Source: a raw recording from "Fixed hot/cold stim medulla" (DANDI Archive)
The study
The authors image live larval zebrafish while the water flowing past them is warmed and cooled, to ask how medulla neurons represent hot and cold. Optical planes were recorded one after another, each during its own run of the same temperature sequence.

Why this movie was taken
It is one plane (index 3) of many, from fish 90, 5 days post fertilisation, nac -/-; Elavl3-H2B:GCaMP6s; it was not chosen for what it shows. The indicator sits in neuronal nuclei: each small spot is a nucleus, brighter when its neuron is active. The plane was aimed at the medulla, but neighbouring regions may be included. One grey panel, 0.893 µm pixels, 0-1068 s in 171 frames, each a 6.3 s average, so faster events are blurred. Contrast is fixed; motion and bleaching are uncorrected, the focal plane can drift, speckle is photon noise, and the picture may be rotated or mirrored. Approximate temperatures: 24.8 °C at start; cooling to 18.4 (27-77 s); stepwise warming with partial coolings to 33.9 (77-225 s); near 32.3 (251-322 s); cooling to 18.4 (322-415 s), held to 498 s; 25 (541-626 s); 32 (661-734 s); cooling to 24.4 by 867 s and 18 by 922 s; from 969 s warming to 28.9, cooling to 25.2 (1051 s), warming to 30.6 at the end.

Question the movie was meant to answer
Does the brightness of individual nuclei change with water temperature, and if so which nuclei, when and in which direction?

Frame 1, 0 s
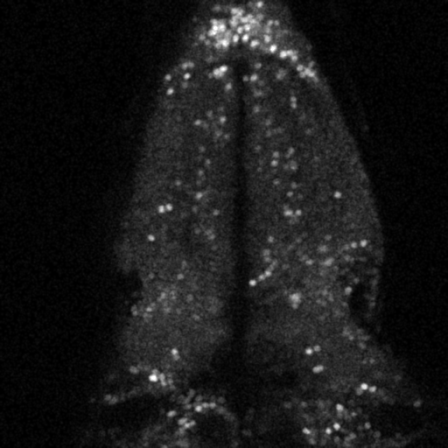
The system is the hindbrain of a living larval zebrafish, cut optically through both halves, with a dark midline between them. From other work, trigeminal and other somatosensory neurons sense water temperature through their skin endings and pass it to the medulla, where circuits convert it into signals for heating, cooling or absolute level that can steer swimming. The experiment will ask which nuclei follow the hot and cold sequence, and whether they track level or change. H2B-GCaMP6s reports calcium inside each nucleus and decays over seconds, so each spot should integrate recent firing.

At present the fish is at about 24.8 °C, before the first cooling, so this is the baseline. The dim expanse in each half is probably filled largely by closely packed quiet neurons: in another fish of this series, similar dim tissue turns into tightly packed bright nuclei within one frame when nearly every neuron lights up. Bright nuclei are sparse here, in loose columns beside the midline, but crowd at the narrow end and form clusters and a short oblique row toward the wider end. The narrow end is probably tailward, since in another plane of this fish the tissue continues past it as two narrow columns, like the approach to the spinal cord. The wider end may include neighbouring regions.

Some nuclei are already bright, perhaps from ongoing firing, but expression and depth also set brightness, so temperature tuning can only be judged from change.

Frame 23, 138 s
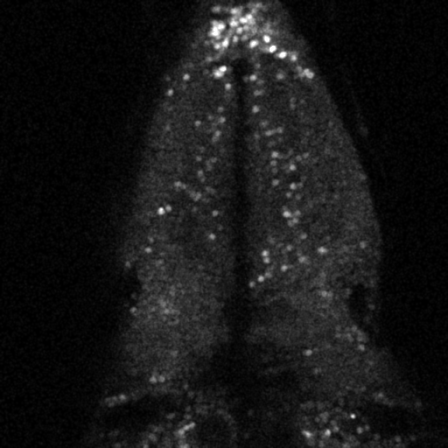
Cooling recruits paired columns of neurons beside the midline. Their nuclei begin to brighten at 38-44 s, reach two to three times their starting brightness by about 82 s, just after the coldest water, and are back at baseline by 101-107 s as the fish is warmed. The symmetry suggests a shared cold-driven input, probably relayed from skin thermosensors, though swimming or arousal evoked by cooling could also drive these cells.

Clusters at the wider end start later, from about 57 s, peak with the columns at 82-88 s and fade more slowly: at 94 s the columns have lost about half their brightness while the clusters keep most of theirs, and both are low by 113 s. The clusters may integrate cold more slowly, but medial tissue also darkens at 94-107 s, so a slight shift in depth probably shapes both time courses. One cycle cannot separate cold level from temperature change.

Many crowded narrow-end nuclei stay bright throughout and rise only by about a fifth, so they show no strong tuning yet. Some clusters bright in the very first frame are much dimmer by 6 s, well before cooling, so their fading reflects settling of the tissue or the onset of imaging rather than suppression by cold.

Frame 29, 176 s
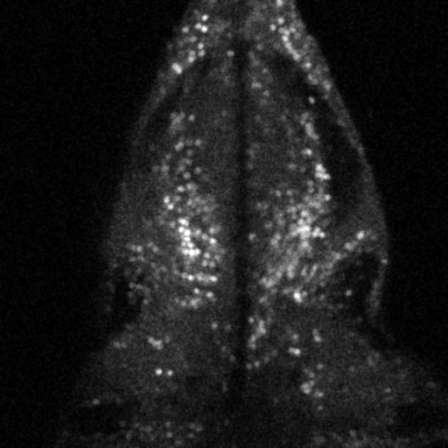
The main change here is in which cells are being sampled, so the dense pair of nuclear columns at 176 s can't by itself be read as a mass response to warming. Until about 151 s the same sparse nuclei hold their places. From 157 s new nuclei enter both halves. By 163-176 s the narrow-end crowd parts into two lateral bands, dark gaps open between these bands and the core, and the cavity at one flank, perhaps the ear, widens. Activity cannot reshape tissue like this. The focal plane has moved in depth, into a different layer of the hindbrain; heating of the water or mount is a possible cause.

Some of these cells are probably warm-activated as well. In another plane of the same fish, paired columns of the same form were already recognisable at 25-28 °C and nearly doubled in brightness at 151-163 s, as the water passed about 30 °C, while the outline held. In this plane, without the columns' earlier brightness, the two causes can't be separated.

One nucleus in the oblique row brightens at 151-157 s, before the largest shift, while its neighbours do not. It is a tentative warm-responsive candidate.

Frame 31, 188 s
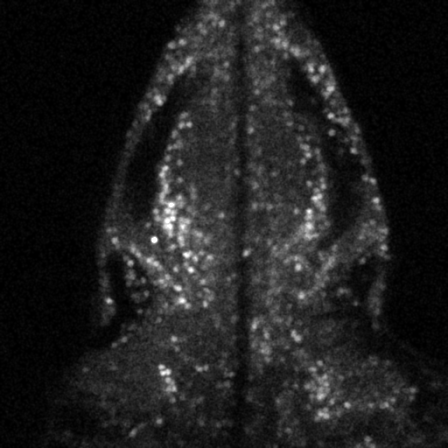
The medulla is still being carried through the imaging plane, so the optical section samples new cell layers faster than any nucleus's activity can be followed. As the stepwise warming continues, the dense columns narrow and come to lie farther from the midline, leaving a dim core, of quiet cells or neuropil, and dark gaps, either fluid or fibre tract, now separate core from lateral bands in both halves. The halves change in sequence: the oblique band of nuclei clear on one side at 176 s sharpens on the other by 182-188 s. That lag suggests the fish lies slightly tilted as it shifts in depth.

One isolated nucleus beside a column is very bright at 188 s but only faint at 182 s; it could be firing or simply have entered the plane. The oblique-row warm candidate can no longer be traced.

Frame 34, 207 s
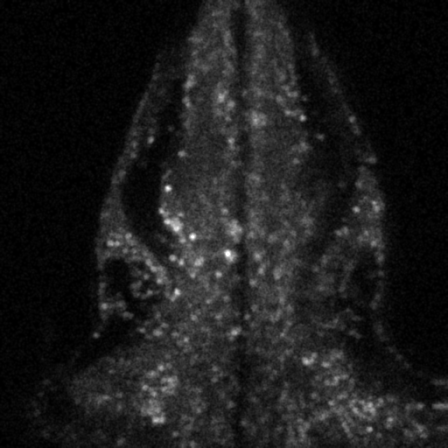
The medulla moves through the imaging plane in steps rather than as a smooth drift. Most of both lateral columns of nuclei has left the section by 195 s. The anatomy then changes less until 201 s, before another jump by 207 s thins the lateral bands at the narrow end and exposes a different set of nuclei beside the midline. Such steps fit brief body movements, perhaps struggling as the water warms, though uneven yielding of the mount could do the same.

One column keeps a compact bright cluster while its partner fades to a few dim nuclei, which supports a tilted fish and needn't mean one-sided activity. In the calmer 195-201 s window, a few cluster nuclei brighten slightly during warming, but small depth shifts could explain this. The isolated bright nucleus from 188 s seems to persist to 195 s, dims by 201 s and can't be matched at 207 s; calcium decay and leaving the plane remain equally possible. The bright nucleus near the midline at 207 s is likewise unproven as warm-activated.

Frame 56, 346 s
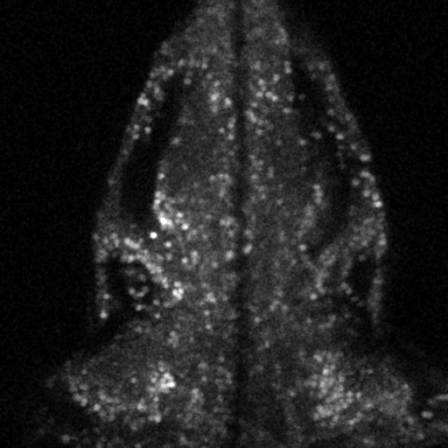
The tissue's depth now seems to follow temperature. The section keeps shifting through the hottest phase, with the last clear change near 239 s, then holds nearly the same nuclei through the 32 °C plateau and on to 339 s, apart from a brief excursion at about 289 s that reverses within two or three frames. After cooling starts the layer holds for nearly 20 s more, then jumps between 339 and 346 s: layers seen during the warming ramp partly return, nuclei reappear along the second lateral column and the narrow-end side bands fill out. Such a reversal favours thermal expansion of the mount or water, with some sticking, over the struggling I suggested earlier.

The plateau gives the first usable window in this layer. A short row of neurons at one column's edge is bright in nearly every frame, as are a few beside the cavity that may be the ear; both drop briefly with the excursion at 289 s. Sustained firing in steady heat is possible, but without a cooler view of these same cells, high expression is equally likely.

At 346 s the wide-end clusters look brighter on both sides, but they do so in the same frame in which the layer changes, so depth explains this better than falling temperature.

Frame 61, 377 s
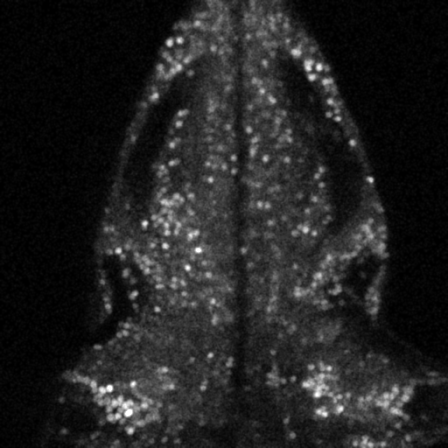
The hindbrain keeps moving back through the imaging plane as the water cools, in pauses and jumps rather than smoothly. A modest shift by 352-358 s is followed by a near-still stretch to 371 s. Then, by 377 s, many nuclei are replaced in both halves: lateral columns spread, the narrow-end side bands fill with bright nuclei, and the bright pair at the oblique band's inner end is lost. These changes cannot be read as cold activation. The renewed return fits thermal contraction of the mount or water, with sticking and slipping.

The 358-371 s pause is more informative. Although the water probably cools by about 2 °C, from 27 to 25 °C, the oblique-band pair, the small group toward the midline and the wide-end clusters hold roughly steady, so these cells show no clear response to that modest cooling. The compact wide-end cluster on the ear-like cavity's side even thins after 352 s, before vanishing at 377 s, as a cluster passing through the focal plane would.

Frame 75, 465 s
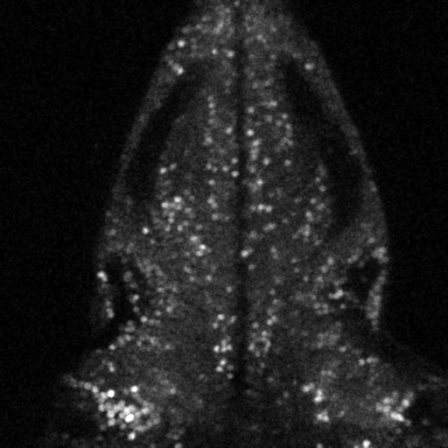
Neurons beside the midline are brightest as the water reaches its coldest. In both halves, medial nuclei gain about half again in brightness between 377 and 427 s, as the water reaches 18.4 °C, then lose about a quarter by 465 s in steady cold. That course suits cold-driven firing that adapts, but the section also changes, abruptly up to about 402 s and gradually after, so focus contributes to the rise and perhaps to the fall.

The continued motion after the water settles at about 415 s shows depth lagging water temperature, as a slowly cooling mount would; creep is also possible. The oblique bands and narrow-end side bands are rich in nuclei until about 421 s, then thin, leaving the medial columns and lateral clusters among dim, probably quiet tissue.

Toward the wider end, neurons beside the midline appear on one side by 408-421 s and on the other by 433-452 s, where one group forms a small ring. This staggered arrival fits a tilted fish better than shared cold drive. One traceable nucleus at the midline brightens from 408 s, peaks at 433-452 s and dims by 465 s in steady cold. It is a tentative cold-responsive, adapting candidate, but slow defocus could do the same.

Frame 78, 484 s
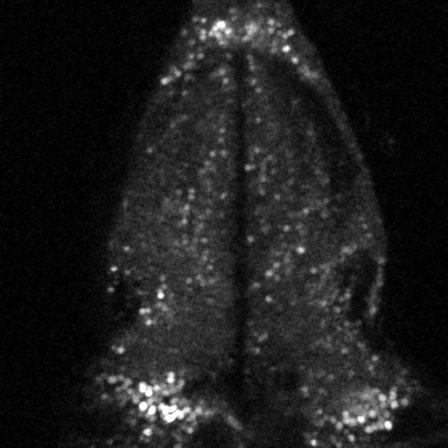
The medulla is still changing depth in steady cold. Because the water has been held near 18.4 °C, the replacement of nuclei here is unlikely to be a response to a new temperature. Movement is slow to 477 s: the ring and its partner group beside the midline thin while the oblique bands lose nuclei. A larger jump by 484 s, possibly mount slip or a body movement, interrupts the gradual motion I described.

The new section is moving toward the starting layer: nuclei begin to crowd across the narrow end, the core is mostly dim, probably quiet cells, and the lateral gap and ear-like cavity nearly close on one side but persist on the other, as a tilted fish would give.

One neuron in the partner group brightens at 471 s and stays bright at 477 s while its neighbours fade, so it may be firing; it is lost at 484 s. Wide-end clusters are bright on both sides, as in the first cooling, but this jump prevents calling them cold-activated.

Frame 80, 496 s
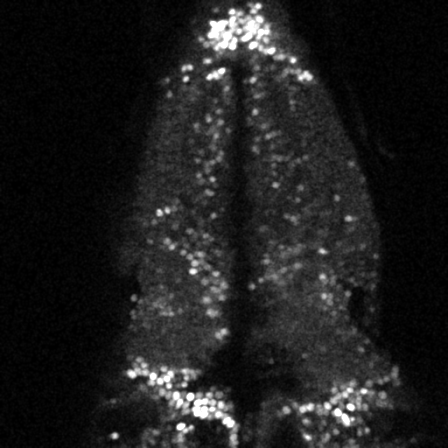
The hindbrain slides, while the water is still held near 18.4 °C, into the layer last seen at the coldest point of the first cooling. The match at 496 s is to about 82-88 s, not to the warmer baseline: medial columns again line the midline, wide-end clusters are bright, and the narrow-end crowd is dense. The same cells bright at both cold points fits cold-driven firing, but the layer changes as they appear, so this arrival alone cannot prove activation. Most of the exchange happens by 490 s, when the lateral gap closes and the ear-like cavity shrinks. The wide-end clusters become bands curving around a dark space, perhaps ventricle.

Beside the midline, a hazy group at 490 s resolves into sharply outlined nuclei by 496 s, continuing an oblique row. Firing would brighten these nuclei without sharpening them, so they are rising into focus. The opposite half shows only a fainter oblique chain, as expected of a tilted fish. Its innermost nucleus dims from 490 to 496 s, through either calcium decay or defocus.

A mount simply catching up with cold water should slow down, so this renewed speed weakens my thermal-lag explanation and favours mount slip or body movement on top of it.

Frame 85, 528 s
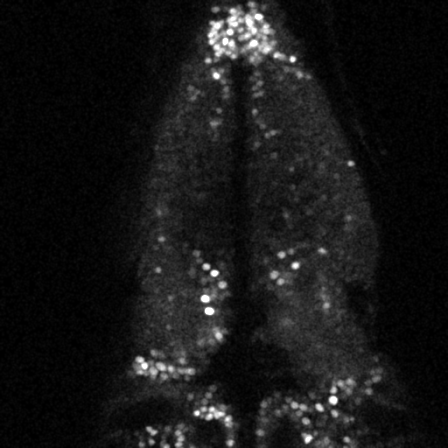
Wide-end neurons lose brightness in place as the medulla rewarms. Up to about 515 s the tissue is still sliding: the medial columns toward the narrow end are stripped away in both halves, leaving mostly dim tissue of quiet cells. By 503-509 s the wide-end nuclei have come fully into view, and from then to 528 s their pattern holds. They are brightest at 509-515 s, with the water still near 20 °C, and by 528 s, at about 23 °C, they have lost roughly a quarter of their brightness on both sides, while the narrow-end crowd keeps its own. Slow loss of focus is possible, but falling cold-driven firing fits the steady pattern better.

The slide slows after warming starts without yet reversing, as a mount lagging the water would; a slip settling down would look similar.

Two neighbouring neurons in one column beside the midline brighten from 484 s, mostly by 503 s, so their rise begins in the steady cold and arrives with the new layer. Focus, or cold-driven firing, explains them better than warming. They then saturate the display to 528 s, so a graded change with temperature cannot be judged.

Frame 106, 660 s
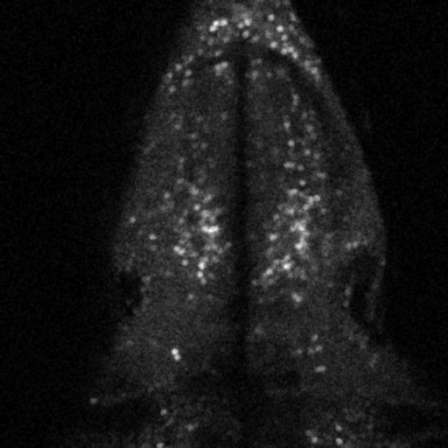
Rewarming quiets the wide-end neurons before the tissue moves: between 528 and 547 s, as the water reaches 25 °C, these clusters fall to less than half their brightness while still in place, and the narrow-end crowd loses little. By 572 s the layer itself has changed. Through the 25 °C hold it settles on the same cells as at 113-151 s, and ear-like cavities open on both flanks.

This return tests the first cold response. The plane crosses the depths of the first cooling at about 25 °C, yet the medial columns stay near baseline brightness, a third to half of their peak near 82 s. That favours cold-driven firing for their first brightening. An oblique row beside the midline is nearly constant from 591 to 641 s, so it shows no clear response to steady 25 °C or early warming.

Between 641 and 660 s, as water warms toward 32 °C, dense paired columns appear and the narrow-end crowd splits around a dark arch, much as at 163-176 s. The tissue has moved, but in another plane of this fish similar columns brighten in place over these same seconds, so warm-driven firing probably contributes. Near the wider end, a nucleus faint at 616-641 s brightens strongly by 660 s with an adjacent one, a tentative warm candidate that the depth jump could equally produce.

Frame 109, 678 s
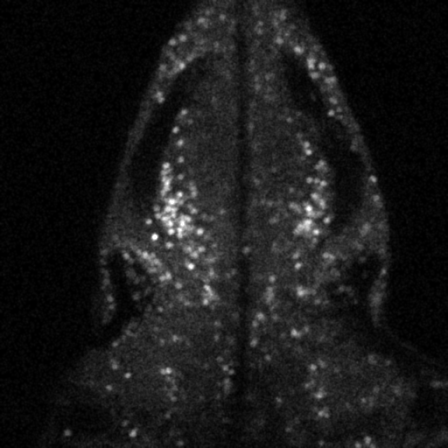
The hindbrain keeps moving through the section although the water has just reached its roughly 32 °C hold, as a mount still catching up with the water would. It repeats the sequence of the first warming: the paired columns of nuclei shift away from the midline, leaving a dim core of mostly quiet cells or neuropil, and dark gaps split this core from the side bands. One half leads: its gap is open by 666 s, while its partner's opens clearly only at 672-678 s, when the second ear-like cavity and an oblique band of nuclei also become distinct. That repeated lag supports a tilted fish. The changing shape of the columns is therefore movement; their high brightness may still include warm-driven firing, since columns like these stay bright in the heat in another plane of the same fish.

The wide-end warm candidate is lost by 666 s as its surroundings change; another pair that brightens nearby at 672 s can't be matched to it, so the candidate should be dropped. At 678 s an isolated bright nucleus appears beside a column, in the same place as that of 188 s. Its return with this layer favours entry into focus, though firing remains possible.

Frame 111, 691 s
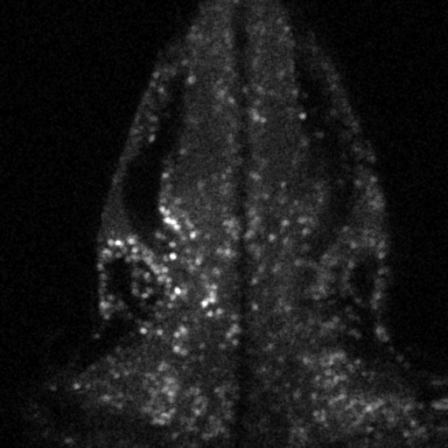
The hindbrain continues through the imaging plane although the water has been near 32 °C for about 30 s, consistent with a mount still catching up, so the loss of bright columns isn't evidence of silencing by heat. Both columns thin by 685 s. By 691 s one has nearly gone, while its partner keeps only a short, bright row along the dark gap, as a tilted fish would show. That row resembles the one in the first 32 °C plateau, but the same layer has returned at a similar temperature, so heat-driven firing still can't be separated from high expression.

On that side, nuclei encircle the ear-like cavity and form a small ring inside it, possibly inner-ear tissue. The wide end fills with hazy nuclei in both halves.

The isolated bright nucleus holds its place at 685 s, but can't be matched at 691 s. Its similarly brief appearance during the first warming favours passage through focus. Two nuclei nearer the midline, bright only at 685 s, could be firing or crossing the plane.

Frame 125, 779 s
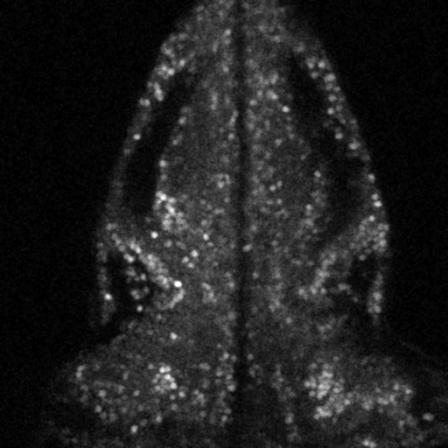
The hindbrain settles by about 704 s into the layer of the first 32 °C plateau and stays there through the hold and early cooling, wobbling slightly in depth, most at 760-766 s. A group of neurons beside the midline, on the side with the ring in the ear-like cavity, is bright at 691 s and missing at 704 s, with only a chain of nuclei there brightening at 754-760 s. Since the section was still changing between 691 and 697 s, passage through focus explains this better than firing that declines in steady warmth.

The short row along the gap is still bright at 766 s, after the water has cooled about 3 °C, so it shows no clear response to that modest drop; high expression gains support. A nucleus beside the midline, in the place of the one bright at 207 s, is visible throughout and brightest at 704, 722 and 766 s without following temperature, perhaps through spontaneous firing. Two of these peaks fall beside depth shifts, so focus may contribute.

By 773 s, near 28.5 °C, the tissue jumps: side bands fill in both halves and the row gives way to a broader cluster. This delayed reversal repeats the previous cooling and supports thermal contraction with sticking, so the brighter wide-end clusters aren't evidence of cooling activation.

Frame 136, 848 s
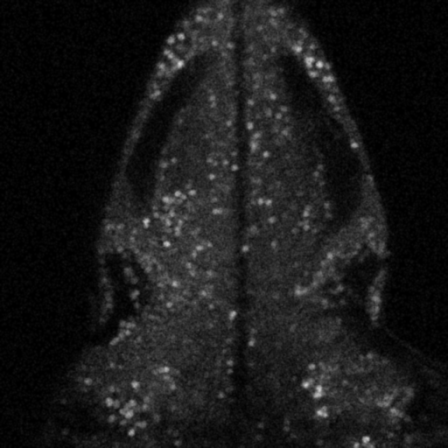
The hindbrain keeps slipping through the optical plane as the water cools from about 28 to 25 °C, so the thinning of bright nuclei is not evidence of warm-cell silencing. The layer nearly holds to 804 s, is replaced by 810-817 s, pauses to 823 s, then moves again between 829 and 842 s. By then the oblique-band tip nucleus and the three neurons nearby are lost, and the side bands keep nuclei mainly at the narrow end. The gaps remain wide and the dense paired columns have not returned, so depth does not simply track water temperature; lag or mount slip could explain this.

Both lateral column clusters brighten at 792 s and fade by 804 s. A shared cooling response is possible, but the hazy column in the opposite half vanishes and returns at the same moments, which favours a depth wobble.

One neuron beside the midline stays traceable and nearly steady, showing no clear cooling response. Another, at the midline toward the wide end, fluctuates and brightens again at 848 s while many cells dim, perhaps spontaneous firing or focus.

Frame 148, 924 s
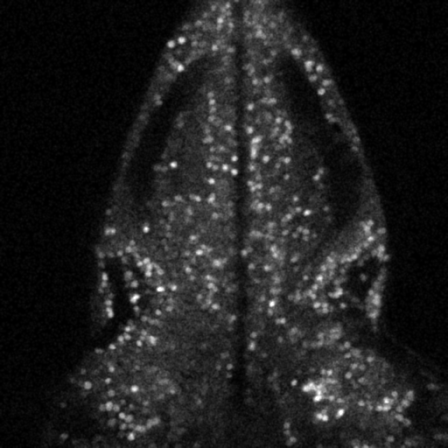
Cooling toward 18 °C again recruits medulla neurons beside the midline. Until 886 s, the hazy section and the loss of one lateral column cluster mainly reflect another depth excursion. From 898 s, nuclei sharpen, then brighten through 924 s as the water nears 18 °C, while the gaps and ear-like cavities largely keep their shape. The section now matches that of the previous cold hold, and medial nuclei in the places bright then rise about threefold between 880 and 917 s, on both sides. A small group beside the midline, faint but recognisable at 848 s, returns in the same arrangement and becomes much brighter. A nearby pair in the opposite half changes little, so a uniform gain in brightness is insufficient. Recurrence at two cold episodes in this layer strengthens the cold response first seen in medial columns of another layer.

Yet nuclei lining the ear-like cavities and the wide-end clusters also brighten, and a new chain beside the midline becomes distinct by 924 s. Better focus, or cold's effect on the indicator, probably contributes, since the section also shifts toward the earlier cold layer as the cells brighten. Cold level and falling temperature remain inseparable.

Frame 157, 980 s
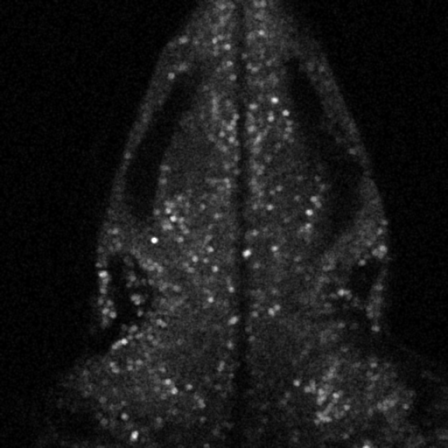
Medulla neurons beside the midline stay bright through the first 20 s or so of the cold hold: the small group recruited by 924 s and the neighbouring medial columns keep their arrangement and much of their brightness to 942 s. If this is firing, its persistence after cooling stopped fits cold level better than falling temperature. The medial columns then fade gently, losing about a quarter by 967 s in steady cold, as they did in the previous hold; adaptation would do this, as would slow defocus.

By 955 s, before warming starts, the section also shifts a little: the oblique bands and wide-end clusters thin, and nuclei on the narrow-end flank fade, then return at 961-967 s. This partial reversal points to a depth wobble on top of any adaptation. By 980 s a further exchange weakens the recruited group along with many surrounding nuclei, so their loss doesn't show silencing by warmth.

A midline nucleus brightens as the water nears 18 °C and is brightest at 955 and 974-980 s, when the water is still below 20 °C. The nucleus in this place also peaked late in the previous cold hold, so a slow cold response is possible and a warm response is unlikely; both late peaks coincide with shifts, so focus contributes.

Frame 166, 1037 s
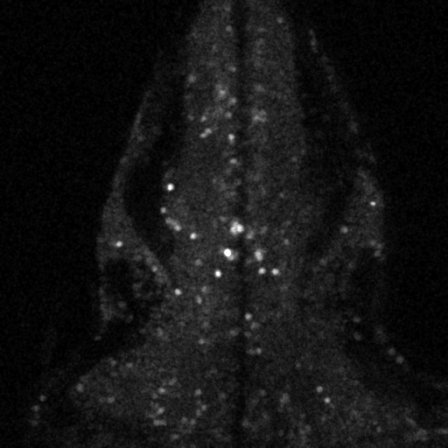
Warming dims much of the hindbrain section before the tissue itself is replaced. From 980 to 1005 s nuclei fade to well under half their brightness in both halves, with some depth wobble. By 1018 s a similar layer is back: the isolated nucleus, midline nucleus and opposite column pair are recognisable, but most nuclei remain dimmer than at 980 s. Falling cold-driven firing would do this. Two other planes of the same fish also dim at this point of the sequence, so defocus is not the whole cause; temperature effects on the indicator may add to it. The isolated nucleus stays bright at 20-29 °C whenever its layer is in view and shows no clear tuning.

At 1005 s the section resembles that of 188 and 678 s, yet the lateral columns, bright then, are now dim at 28.7 °C. Their earlier brightness therefore probably included firing that brief warming after cold has not restored.

Two neighbouring neurons between column and midline are brighter at 1018 s than at 980 s, but nuclei in those places were also bright in the cold at 942 s, so they are weak warm candidates. From 1024 to 1030 s the layer is replaced. Several neurons flanking the midline hold position and brighten by 1037 s while parts of the gap-side row dim. Warmth-evoked firing is possible, but continuing tissue movement makes focus equally plausible.

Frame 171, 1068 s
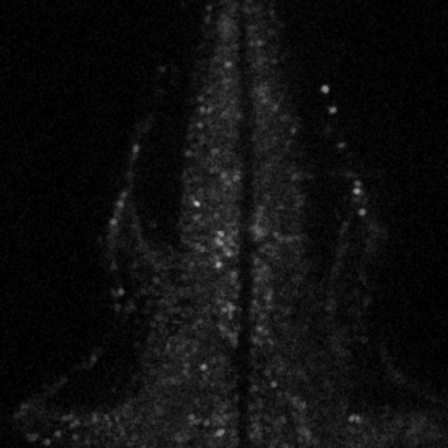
The hindbrain slips through the optical plane again, so the last temperature swing cannot be read as neural tuning. The neurons flanking the midline, which brightened by 1037 s, stay bright at 1043 s with a few neighbours added, then most dim by 1049 s as the water cools toward 25 °C. Warm-evoked firing that falls on cooling would do this, but the gap-side row has already vanished by 1043 s and the ear-like tissue is changing. One of the bright nuclei also lies where a nucleus peaked at 207, 704 and 766 s, at quite different temperatures but each time beside a layer change, so passage through focus is the better explanation.

By 1055-1062 s, as rewarming starts, the section is replaced by two narrow columns of small nuclei along a sharper midline, a layer not described earlier. Another, higher-numbered plane of this fish starts in similar anatomy, so the tissue has moved beyond its hot-phase layer although the water is only 25-29 °C. That argues for mount slip on top of thermal expansion.

By 1068 s the layer roughly holds; a medial cluster fades slightly, while nuclei along one outer flank, perhaps outside the brain, brighten. Warm activation is possible, but unproven. The medial neurons recruited near 18 °C remain this plane's best thermal candidates.

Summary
In larval zebrafish, skin thermosensors relay water temperature to the medulla, where circuits can represent its level or its change (known from other work). Here, nuclear GCaMP6s should report each neuron's recent firing, but the hindbrain kept moving through the optical plane. The baseline layer had sparse bright medial nuclei among dim, probably quiet, closely packed cells (0 s). Paired medial columns brightened two- to threefold in the first cooling (38-88 s) and were back at baseline by 101-107 s. From 157 s, warming brought in layers with bright lateral columns, dark gaps and ear-like cavities; cooling partly reversed this (346 s). Medial neurons were bright again as the water reached 18 °C (402-452 s), and by 496 s the layer of the first cold peak was back. Wide-end clusters then faded in place during rewarming (509-547 s), and the same cells as at 113-151 s filled the 25 °C hold (572-641 s). The second warming repeated the first sequence (641-766 s). Medial neurons brightened once more near 18 °C (898-942 s), then much of the section dimmed on rewarming (980-1005 s). A previously unseen layer filled the section by 1055-1068 s. Thermal expansion with a lagging, slipping mount probably explains most of the movement.

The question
Yes for cold, tentatively; unproven for warmth in this plane. Three observations support cold-driven firing. Medial columns brightened on both sides at 38-88 s, but stayed near baseline when the same depths were crossed at 25 °C (553-641 s). Wide-end clusters fell to less than half from 521 to 547 s while still in place, as the water warmed from about 22 to 25 °C. Medial neurons in another layer were bright in two cold episodes (402-452 and 905-967 s) and faint near 25 °C (804-867 s). In the two long holds they stayed bright after cooling stopped and then faded by about a quarter, which suggests cold level with adaptation. Medial nuclei in another fish also brightened in the first cooling. Focus and temperature effects on the indicator may still contribute. The lateral columns (163-188, 660-685 s) may be warm-driven: similar columns brighten in place above about 28-30 °C in another plane of this fish, and here they were dim in a similar layer at 28.7 °C soon after cold (1005 s). Warm candidates at 1018 and 1037-1043 s are weak. Some neurons showed no clear response: the oblique row at 591-641 s, the gap-side row to 766 s, and an isolated nucleus seen between 20 and 32 °C. Brightness changes during layer exchanges at 157-207, 377, 484-496, 641-691 and 1024-1068 s cannot be assigned to temperature.

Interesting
1. Tissue depth follows thermal history. The layers at 346 and 773-779 s match, both in early cooling near 28-29 °C, so thermal drift can mimic reproducible tuning. Two other planes of this fish also shift in step with the sequence, and a third lost the tissue after the first heating, whereas another fish kept its outline. I'm fairly confident of the association, less of the cause. Test: repeat with beads in the agarose and rapid volumetric imaging, including a constant-temperature control.

2. Rewarming after cold dims much of the section (980-1005 s), and two other planes of this fish are also dim at that point and after the earlier cold hold. This could be loss of cold drive, a rebound quieting of the medulla, or the indicator's own response to temperature. I'm confident of the dimming, unsure of its cause. Test: co-express a nuclear red reference and hold the fish at 25 °C after matched cold and warm periods.

3. Nuclei form a small ring inside one ear-like cavity (346, 691 s). They may be inner-ear sensory or neuronal cells, with tilt hiding their partners. I'm moderately confident of the structure, unsure of its identity. Test: take an anatomical stack with hair-cell and neuronal markers, then image with vibration and temperature steps.

